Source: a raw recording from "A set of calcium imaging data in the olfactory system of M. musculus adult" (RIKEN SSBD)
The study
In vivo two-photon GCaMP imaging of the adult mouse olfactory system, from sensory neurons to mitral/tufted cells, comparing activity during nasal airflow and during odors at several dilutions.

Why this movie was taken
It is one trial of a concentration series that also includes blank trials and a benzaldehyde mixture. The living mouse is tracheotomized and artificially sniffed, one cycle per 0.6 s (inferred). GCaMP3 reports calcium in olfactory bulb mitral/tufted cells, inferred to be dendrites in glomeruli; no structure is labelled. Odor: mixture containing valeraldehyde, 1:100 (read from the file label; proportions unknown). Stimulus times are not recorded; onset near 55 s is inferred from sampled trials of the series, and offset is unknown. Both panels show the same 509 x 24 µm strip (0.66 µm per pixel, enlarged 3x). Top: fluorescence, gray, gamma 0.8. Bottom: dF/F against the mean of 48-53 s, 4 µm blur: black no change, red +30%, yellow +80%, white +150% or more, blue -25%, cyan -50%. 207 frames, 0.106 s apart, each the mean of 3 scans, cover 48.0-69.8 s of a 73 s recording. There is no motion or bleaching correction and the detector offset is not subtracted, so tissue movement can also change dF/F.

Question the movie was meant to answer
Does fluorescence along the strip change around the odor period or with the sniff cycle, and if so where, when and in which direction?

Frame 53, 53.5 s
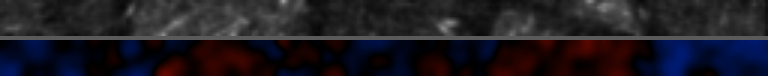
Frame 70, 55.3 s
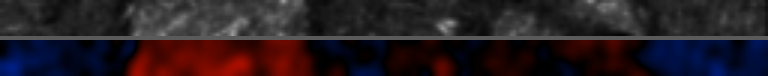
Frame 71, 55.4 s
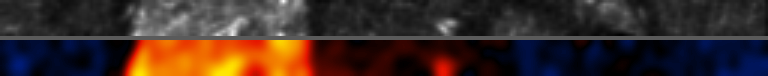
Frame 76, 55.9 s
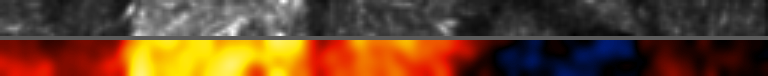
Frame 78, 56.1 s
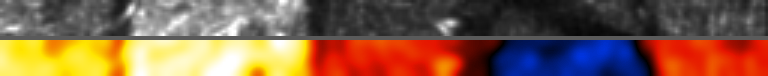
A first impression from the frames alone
One early pulse before lasting silence: possible depolarization block of sensitive sensory axons. Seen, per the measurements in the notes: the territory gives one pulse of about 12% at 55.6 s, roughly 0.2 s before its expected airflow peak, then falls steadily and loses its rhythm. The notes report a larger early pulse (34%) at 1:300 and a retained rhythm at 1:8100. Established: strong odor can drive sensory neurons into depolarization block or deep adaptation, leaving them unresponsive. Inference: a brief burst followed by loss of both odor and airflow responses, with slow recovery, fits a sensory axon population pushed past its working range. The smaller pulse at higher concentration could be a burst cut short. The simple model is strained because this mixture does not excite the territory at 1:8100.

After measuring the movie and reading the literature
One early calcium rise before an odor silences a glomerulus
In one mouse, a patch of smell-processing tissue that pulses with each artificial sniff rose 0.2 seconds early when a strong odor mixture arrived and then stayed silent to the end of the clip in 2 of 2 strong-odor trials, but why it fell silent was not tested.

What was not tested comes first. These files show calcium in output-neuron dendrites, not in sensory neurons; there is one mouse and one trial per dose. The cause of the silence is therefore open.

Before odor, the far territory brightens with every artificial sniff, in a 0.60 s rhythm of about 21%. The rhythm is exact: in each strong-odor trial, 12 of 12 baseline cycles begin within 0.03 s of the fit. Then one rise comes 0.20 s early at 1:100 and 0.21 s early at 1:300. Its peak is 0.12 s early at 1:100 but on time at 1:300, so the first reader's timing holds for the rise, not the peak. The pulse is of ordinary airflow size at 1:100 (+27%) and large at 1:300 (+71%). In 2 of 2 strong trials the territory then falls to about -60% and its rhythm disappears to the end of the clip, about 13 s. In the one trial at 1:8100 the rhythm only weakens and recovers.

Averaging, display scaling and stray light do not explain the rise: it is seen in the raw-intensity panel, exceeds the frame interval, and stands above the dark gaps beside the territory. A flow change at switching is less secure as an exclusion, because the blank trial also rises near this time, within its range by one measure and above it by another.

Brief excitation followed by inhibition is the best account, at about 65%, and its site is undetermined. For a sensory site, at 1:300 two of four neighbors are near baseline after odor while the territory stays silent. Against it, the other two stay raised, and inhibition alone gives no early rise. For inhibition within the bulb, the significant dip follows recruitment of two neighbors. Against it, the signal begins to fall before they are recruited, at about the usual decay speed.

Depolarization block, about 18%, fits the sequence and the smaller pulse at the higher dose. It fits poorly with suppression at 1:8100, and with the nearly six-fold fluorescence sustained in the benzaldehyde-mixture trial. A mixture of agonist and inhibitor could rescue it.

The nearest paper opened, PMC12236928, reports a short window for exciting output neurons before inhibition arrives. Silencing by depolarization is described in sensory neurons lacking OMP, while controls keep firing (PMC7198493). What is left as new is one case: one early rise, then about 13 s without the airflow rhythm, in two trials. The source paper could not be read and may plot this trial. Repeats, single components and imaging of this glomerulus's sensory terminals would decide.

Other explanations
1. Depolarization block or deep adaptation of sensory axons, about 18%. Untested.
For: rise then lasting silence in 2 of 2 strong trials; smaller pulse and earlier peak relative to schedule at the higher dose, as a burst cut short would give; no recovery within the clip; the territory is highly sensitive to the benzaldehyde mixture and the valeraldehyde mixture's proportions are unknown.
Against: 0 of 1 weak-dose trials shows excitation, and the territory is suppressed there; the benzaldehyde mixture drives it at +339 to +488% for about 13 s without silencing, although in that trial it may be below its blocking dose; the 1:100 pulse is only airflow-sized. These count against the simple one-agonist model, not against a mixture of an agonist and an inhibitor.

2. Flow or valve change at switching giving a mechanical pulse, about 10%.
For: the blank territory rises 16 points near 55.5 s and its residual reaches 34 points at 55.95 s, more than its held-out maximum of 26; the mid territory responds in the blank.
Against: the 6-frame step in the blank is within its own baseline range (19 points), its rise is slow rather than a pulse, and pulse size differs more than two-fold between doses (one trial each).

3. Stray light as the whole cause, about 3%: gaps too dim, profile structured. It does explain most of the 1:8100 peak.

4. Motion, focus or bleaching, about 4%: at most 1 px at the pulse; the rhythm recovers at 1:8100. A small focus change during odor is not excluded, but would not erase the rhythm alone.

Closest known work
Nearest: PMC12236928 (opened in excerpts). M/T cells can be driven only in a short early window before inhibition attributed to earlier-active glomeruli; the window shortens in benzaldehyde. Same: brief excitation, then suppression under odor. Differs: tens to hundreds of milliseconds within a sniff, with optogenetic probes. Left as new: only the particular case of one early rise followed by loss of an airflow rhythm for about 13 s, in one glomerulus-sized territory (2 trials).

PMC8059884 (opened in excerpts): M/T suppression nearly always comes with reduced glutamate input; biphasic glutamate responses in 3.5% of pairs; adaptation grows at the highest dose. Same: biphasic and presynaptic possibility. Differs: no loss of airflow rhythm across mixture doses in the passages read.

PMC11908152 (opened in excerpts): M/T glomeruli with decreasing or rise-then-fall dose curves, modeled by intra- and interglomerular inhibition. Differs: amplitudes, not an early pulse.

PMC7198493 (opened in excerpts): OMP-lacking sensory neurons go silent after burst firing through sustained depolarization, including with repeated air puffs; controls keep firing. Same: the proposed mechanism. Differs: knockout, recordings from sensory neurons.

PMC7335155 (opened in excerpts): widespread mixture antagonism in sensory neurons; different readout.

PMC6597857 (opened in excerpts): inhalation-linked M/T suppression; single slow inhalations.

Not opened: Inagaki et al. 2020 on inhibition, antagonism and synergy in sensory neurons, known only from a citation in a check.

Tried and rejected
Withdrawn on checking: the peak as 0.2 s early (it is 0.12 s early at 1:100 and on time at 1:300); silence outlasting 'most' neighbors (2 of 4 at 1:300); 'at least 14 s' (about 13 s); +488% as 'almost five-fold' (it is nearly six-fold of baseline); a stated interpretation of 'not supported' (now 'cannot tell', since block was not testable).

Rejected: the +39% peak at 1:8100 as a pulse (stray light). Not decisive: the blank rise (within range by one measure in a check, above it by another). Phase-correlation motion failed on a library argument and was replaced by landmark matching. A paper id recalled from memory opened an unrelated article and was discarded. Ten searches did not find the source paper.

